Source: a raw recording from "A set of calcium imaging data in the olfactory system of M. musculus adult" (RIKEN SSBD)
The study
In vivo two-photon GCaMP imaging at several levels of the adult mouse olfactory system, comparing activity during nasal airflow and during odors at several dilutions.

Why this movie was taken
It is one trial of a concentration series with valeraldehyde and benzaldehyde; this one is a blank without odor (inferred from the file name). The living mouse is tracheotomized, with artificial sniffing at one cycle per 0.6 s (inferred). GCaMP3, brighter when calcium rises, reports mitral/tufted cells of the olfactory bulb, probably their dendrites in glomeruli (inferred). Both panels show the same 509 x 24 µm strip, 0.66 µm per pixel. Top: fluorescence in gray, fixed contrast, lightly smoothed. Bottom: dF/F against the mean of 48-53 s, blurred by 4 µm: black no change, red +30%, yellow +80%, white +150% or more, blue -25%, cyan -50%. There are 207 frames, 0.106 s apart, each the mean of 3 scans, from 48.0 to 69.8 s of a 73 s recording. Stimulus and sniff times are not recorded; odor trials of this series start at about 55 s (inferred). No motion or bleaching correction, so movement or focus shifts can change dF/F.

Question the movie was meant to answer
Without odor, does the mitral/tufted cell signal change during artificial sniffing, and if so where and when?

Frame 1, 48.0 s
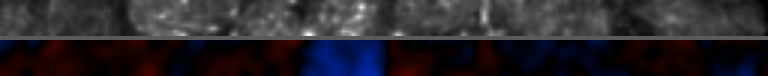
Mitral and tufted cells of the olfactory bulb send their apical dendrites into glomeruli, where axons of sensory neurons sharing one odorant receptor release glutamate onto them. Periglomerular and short-axon cells shape this input, so dendrites within one glomerulus tend to rise and fall in calcium together. The strip probably cuts a row of these glomeruli: textured GCaMP3-filled neuropil domains, tens of micrometers wide, separated by darker gaps. In other work, airflow alone drives sensory-neuron input in about half of all glomeruli [PMC13116878], and mitral/tufted cells can follow sniffing without added odor [PMC7378796]. This presumed blank trial asks how much of the signal comes from airflow, residual odor or intrinsic bulb activity.

At present the glomeruli are not all in the same state. One bright domain near the middle, about 50 µm wide, sits about 10% below its own 48-53 s mean, while its neighbors stay within 2-3% of theirs. Because that mean includes the coming seconds, this glomerulus must be more active later in the window; it is probably in a trough of ongoing activity, rather than being inhibited by a stimulus. The sharp confinement to one domain argues against whole-field movement, though a single frame cannot separate a sniff-linked trough from a slower spontaneous one.

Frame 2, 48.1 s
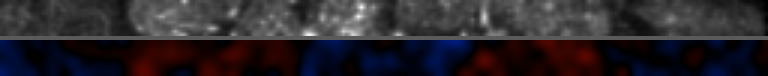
The dendrites of the middle glomerulus are probably being depolarized again. Within about 0.1 s their GCaMP3 signal climbs from about 10% below their mean to only 3% below it, across most of the domain, and the raw neuropil brightens too. A rise this fast and coherent fits many mitral/tufted tufts sharing one burst of excitation, with calcium entering through voltage-gated channels and NMDA receptors. This supports the earlier reading of a trough in ongoing activity, although one upstroke cannot show whether a sniff drives it.

The other glomeruli do not follow together: the two domains on one side of the middle one, and one farther along the other side, reach about 4% above their means, while the immediate neighbor between slips about 4% below its own. Such opposite shifts are hard to explain by a uniform focus change and may reflect different activity phases, but they are small enough to need confirmation in later frames.

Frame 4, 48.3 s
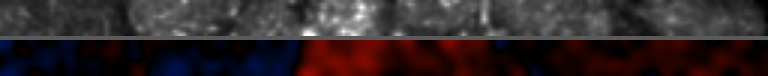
The middle glomerulus is still filling with calcium, so the upstroke is a sustained burst of dendritic excitation lasting about 0.3 s. Its GCaMP3 signal passes its mean at 48.2 s and reaches about 12% above it now. The neighbor that had slipped below its mean follows about 0.1 s later, to about 6% above. The domain beyond that one has already crested, at about 5% at 48.2 s, while the last domain rises only to about 4%.

Meanwhile the two glomeruli on the other side of the middle one fall from about 4% above to 2-3% below their means, with a sharp border against the rising domain. This strengthens the idea of different activity phases: their tufts are probably between bursts as calcium is cleared, perhaps helped by periglomerular inhibition, which the movie cannot show. The neuropil texture stays in place, which argues against a sideways shift. The middle domain's 0.3 s climb equals half the inferred sniff cycle, but only repetition would support sniff locking.

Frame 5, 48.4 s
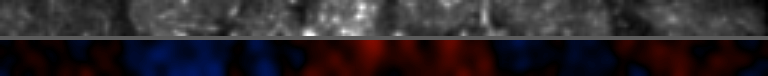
The middle glomerulus has passed its peak: its mitral/tufted tufts are probably depolarized less strongly, so calcium removal now outpaces entry. GCaMP3 there falls from about 12% to 6% above its mean, losing nearly a third of the preceding climb in 0.1 s. That is plausible for clearance plus GCaMP3's own slow decay, so no active inhibition is required. The neighbor that rose later holds at about 6%, consistent with its burst trailing by roughly one frame.

Farther along that side, one domain slips about 3% below its mean while the last stays 3% above. On the opposite side, the larger glomerulus falls further, to about 6% below its mean, and the smaller one next to the middle stays about 3% below. These mixed directions, with the texture fixed in place, still favor separate glomerular phases over a shared focus shift, although the smallest changes are near noise. A sniff-driven rhythm would need the middle domain to return to its trough and rise again about 0.6 s after the first upstroke.

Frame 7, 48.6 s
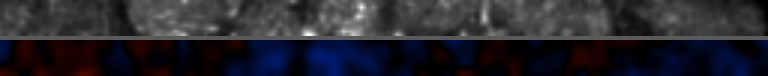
The middle glomerulus has run through its burst and is heading back toward a trough, as its mitral/tufted tufts probably lose excitation and clear calcium. Its GCaMP3 signal is below its mean by 48.5 s and about 7% below now, still shallower than at 48.0 s. About 0.6 s after that first trough, this fits the inferred sniff cycle, but one swing is not yet a rhythm. The fall of about 19 percentage points in 0.3 s is compatible with GCaMP3, whose calcium-release half-time is roughly 0.13 s in vitro [PMC4630588]; focus shifts are not needed to explain it, though not excluded.

The later-rising neighbor also drops, to about its mean, while the last domain beyond slips about 3% below. On the other side, the larger glomerulus stays about 7% low until 48.5 s, then returns to its mean, consistent with a different phase. The smaller one between it and the middle remains about 5% low, without a clear beat of its own.

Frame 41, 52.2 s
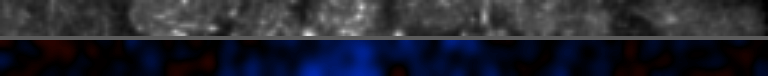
The mitral/tufted tufts of the middle glomerulus are cycling repeatedly, so the swing at 48 s was one beat of a persistent rhythm. Its GCaMP3 signal leaves a trough about 12% below its mean at 51.6 s, peaks about 6% above at 51.9 s and is back near 11% below now. This 0.6 s interval matches the inferred sniff cycle. The last swing, about 18 percentage points, is close to the 22 at 48 s; individual peaks vary from about 5 to 12%, with no steady build-up or adaptation.

Most glomeruli also keep their own phase over these beats: the larger one crests about 0.15 s before the middle, the nearest neighbor on the other side just under 0.1 s after it, and the domain beyond the larger one nearly in antiphase. The smaller one beside the middle instead wanders, from 10% below its mean at 51.2 s to 7% above at 51.6 s, without a reliable beat, so slower intrinsic activity probably dominates there. Airflow activating mechanosensitive sensory neurons, with input timing differing between glomeruli, would probably produce the phased pattern without odor. The fixed texture argues against sideways motion, but without sniff times, rhythmic focus shifts remain possible.

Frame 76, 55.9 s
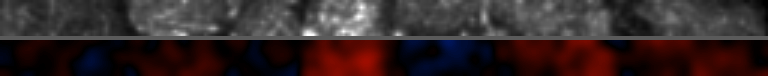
A slower change begins on top of the sniff-like rhythm, about when odor trials would start. The last domain on the far side, which had not exceeded about 4% above its mean, reaches 7% at 55.4 s and 12% at 55.5 s, together with a 14% peak in the middle glomerulus. In the next trough, at 55.7-55.8 s, the middle one falls only about 2% below its mean, against 11% at 55.2 s, and it already stands 12% above now. The domain before the last also climbs to about 7%. Tufts in these glomeruli are probably receiving extra excitation between and during beats; residual odor, altered airflow at a valve or intrinsic drive could each supply it, and so far it has lasted less than a second.

The rise is selective: the nearest neighbor on that side stays near its mean or slightly below, and the larger glomerulus merely continues its own beat, dipping about 7% below its mean at 55.6 s, just after the middle one peaks. Unchanged texture and quiet glomeruli in between make a shared movement an unlikely cause, though focus is not measured.

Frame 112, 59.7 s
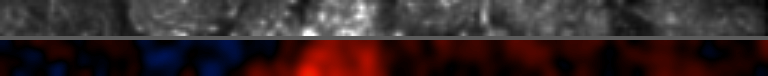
The middle glomerulus has moved to a higher calcium level while its sniff-like rhythm continues. Its peaks climb to 27% above its mean at 56.7 s and then ease slowly, to 23% at 59.1 s and 21% at 59.6 s, while most troughs stay 1-7% above the mean. Averaged over each beat it sits about 11-16% up, and its swing of about 20 percentage points is as large as before, so the whole rhythm has been lifted rather than compressed. Its tufts probably receive sustained extra input on which the sniff-like drive rides.

Other glomeruli join with different time courses. The farthest domain peaks first, at about 16% at 56.1 s, and is nearly back to its mean beat by 59 s, as a fast-adapting input would be. The domain beside it is slower, peaking near 14% at 57.8 s and still beating to 10-12% afterward; the smaller neighbor lifts only briefly, to about 8%. The larger glomerulus keeps dipping about 0.2 s after each middle peak and shows no sustained rise. Such selectivity argues against a field-wide brightness change, and bleaching would lower the signal. Residual odor, changed airflow and intrinsic drive all remain possible; without stimulus times, the rise cannot be assigned to the blank.

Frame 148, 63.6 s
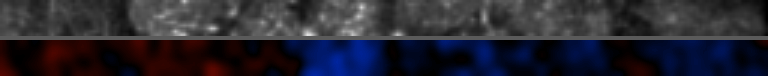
The middle glomerulus has lost its raised calcium level, so that shift was temporary. It held until 61.4 s, still peaking about 25% above its mean, then dropped within about two beats: the next peaks reach only 13-14%, and the trough at 62.4 s falls 9% below. Now its GCaMP3 signal goes from 6% below its mean at 62.9 s to 10% above at 63.2 s and 12% below, a swing about as large as before. Its tufts have probably lost the extra drive while the sniff-like input continues. So abrupt an end after about six seconds fits an input being switched off better than steady drift, though a reversible focus shift is not excluded.

The domain before the last, still beating to 11-12% at 60-61 s, returns close to its mean as well. The farthest domain goes further, staying about 3-8% below its mean with no peak above it, so its tufts may be less driven or suppressed after their earlier rise. The smaller neighbor makes a slow dip to about 9% below at 61.3-61.9 s. The larger glomerulus still reaches 8-9% above its mean at 63.0-63.1 s, just before the middle one peaks, so bleaching across the whole strip cannot explain the losses.

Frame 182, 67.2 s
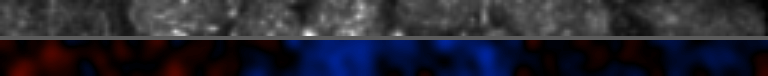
The middle glomerulus has returned almost to its opening rhythm, so its mid-recording rise left little lasting change in these mitral/tufted tufts. Just after 63.6 s its beats were weak at the top: the peak near 63.8 s stopped 1% below its mean and the one at 64.5 s reached only 2%, between troughs of 13-14% below. From 65.0 s peaks exceed the mean again. The latest beat runs from 10% below at 66.5 s to 9% above at 66.8 s and 11% below now, a 20-point swing trough to trough in 0.6-0.7 s, like 48-52 s. A brief loss of excitability or of input after the sustained drive would explain the dip.

The staggered order also persists: the larger glomerulus crests at 66.6 s, the middle one at 66.8 s and the domain beyond the larger one at 67.0 s. Repeating offsets probably reflect airflow-driven input with glomerulus-specific timing.

The farthest domain on the other side hardly exceeds its mean but is creeping back, from about 5% below it to 1-3% below. A narrow bright structure between glomeruli on that side sinks to 9-14% low with little pulsing; slow local focus drift or a slow fall in its own calcium could explain this.

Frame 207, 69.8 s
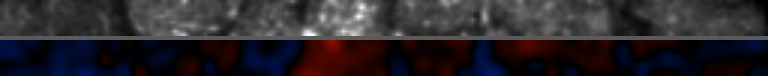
The middle glomerulus ends the recording on another upstroke, so its mitral/tufted tufts are still being excited at the inferred sniff rate. Its GCaMP3 signal falls from about 5% above its mean at 69.2 s to 7-8% below at 69.5-69.6 s, then climbs to about 8% above now. The drop takes about as long as the rise, 0.2-0.3 s.

Each neighbor again runs on its own timing: the larger glomerulus crests at 69.6-69.7 s, before the middle one, while the domain beyond it peaks at 69.5 s, during the middle one's trough. Opposite phases in fixed texture fit airflow-driven input with glomerulus-specific timing better than one uniform movement. The farthest domain has come back to about its mean. The narrow structure is still 4-10% low without a clear pulse, compatible with slow local change in focus or calcium.

So rhythmic signals persist without presumed odor from beginning to end. The one prolonged event, the selective rise from about 55.4 to 62 s in the middle glomerulus and, more briefly or weakly, in the two far domains, reversed. Without sniff times, airflow remains the probable cause of the beats, not a proven one.

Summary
Sensory-neuron axons excite mitral/tufted dendrites within glomeruli, and GCaMP3 reports the resulting calcium entry. In this strip, the middle glomerulus rose and fell throughout the recording every 0.60 s, matching the inferred sniff cycle, with a swing of about 18 percentage points around its 48-53 s mean. Most neighbors cycled more weakly, each with its own stable timing; the smaller one beside the middle wandered slowly without a reliable beat.

From about 55.4 s a slower rise was added. The middle glomerulus peaked at 27% at 56.7 s, averaged about 11-16% up per beat, held until 61.4 s and was back by about 63 s. The farthest domain rose at the same moment, peaked at 16% at 56.1 s, faded by 59 s, then dipped about 5% below its mean. The domain beside it rose more slowly, to 14% at 57.8 s. Airflow-sensitive input probably drives the beats; the cause of the slower rise is unknown.

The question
Partly answered. The signal does change without presumed odor, in two ways. First, beats at the inferred sniff period continue from beginning to end in the middle glomerulus (half-swing about 9%) and, at 3-6%, in most others. The larger glomerulus crests about 0.14 s before the middle one, the nearest neighbor on the other side 0.09 s after it, and the domain beyond the larger one about 0.25 s after. These offsets also hold before odor in four odor trials of the same field. Second, three glomeruli rise between 55.4 and 62 s while the larger glomerulus and the nearest neighbor on the other side show no comparable rise. Odor responses in the four other trials start at about 55.0-55.4 s, and some domains change again at about 61-62 s, so this rise falls in the stimulus window.

Movement is an unlikely cause of the beats: the image stays within 0.15 pixel of its mean position, and in the valeraldehyde 1:100 trial the middle glomerulus stops beating while the farthest domain beats strongly in the same frames. Focus is not directly measured, and without sniff or valve times neither sniff locking nor a response to the blank is proven.

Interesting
1. The slow rise fills the stimulus window of a blank trial. The smaller glomerulus and the nearest neighbor on the other side, which responded strongly in all four odor trials, barely changed here, which makes carry-over of those odors less likely than a flow or pressure change, a solvent smell or intrinsic drive. I am sure of the rise, not of its cause. Repeat blanks with valve and flow recorded, odor-free tubing, and trials without valve switching.

2. Glomeruli peak in a fixed order that survives the slow rise. Receptor-specific airflow sensitivity or local inhibition could set it. Confidence in the order is high, in the mechanism moderate. Vary or stop the airflow, average by sniff phase, and image sensory axons in the same glomeruli to see whether the order is already present in their input.

3. The same event has different time courses: fast and followed by an undershoot in the farthest domain, slower beside it, sustained in the middle. Adaptation of sensory input or delayed inhibition could explain this. Confidence is low from one trial. Repeat blanks, and compare sensory-axon imaging with local block of GABA receptors.

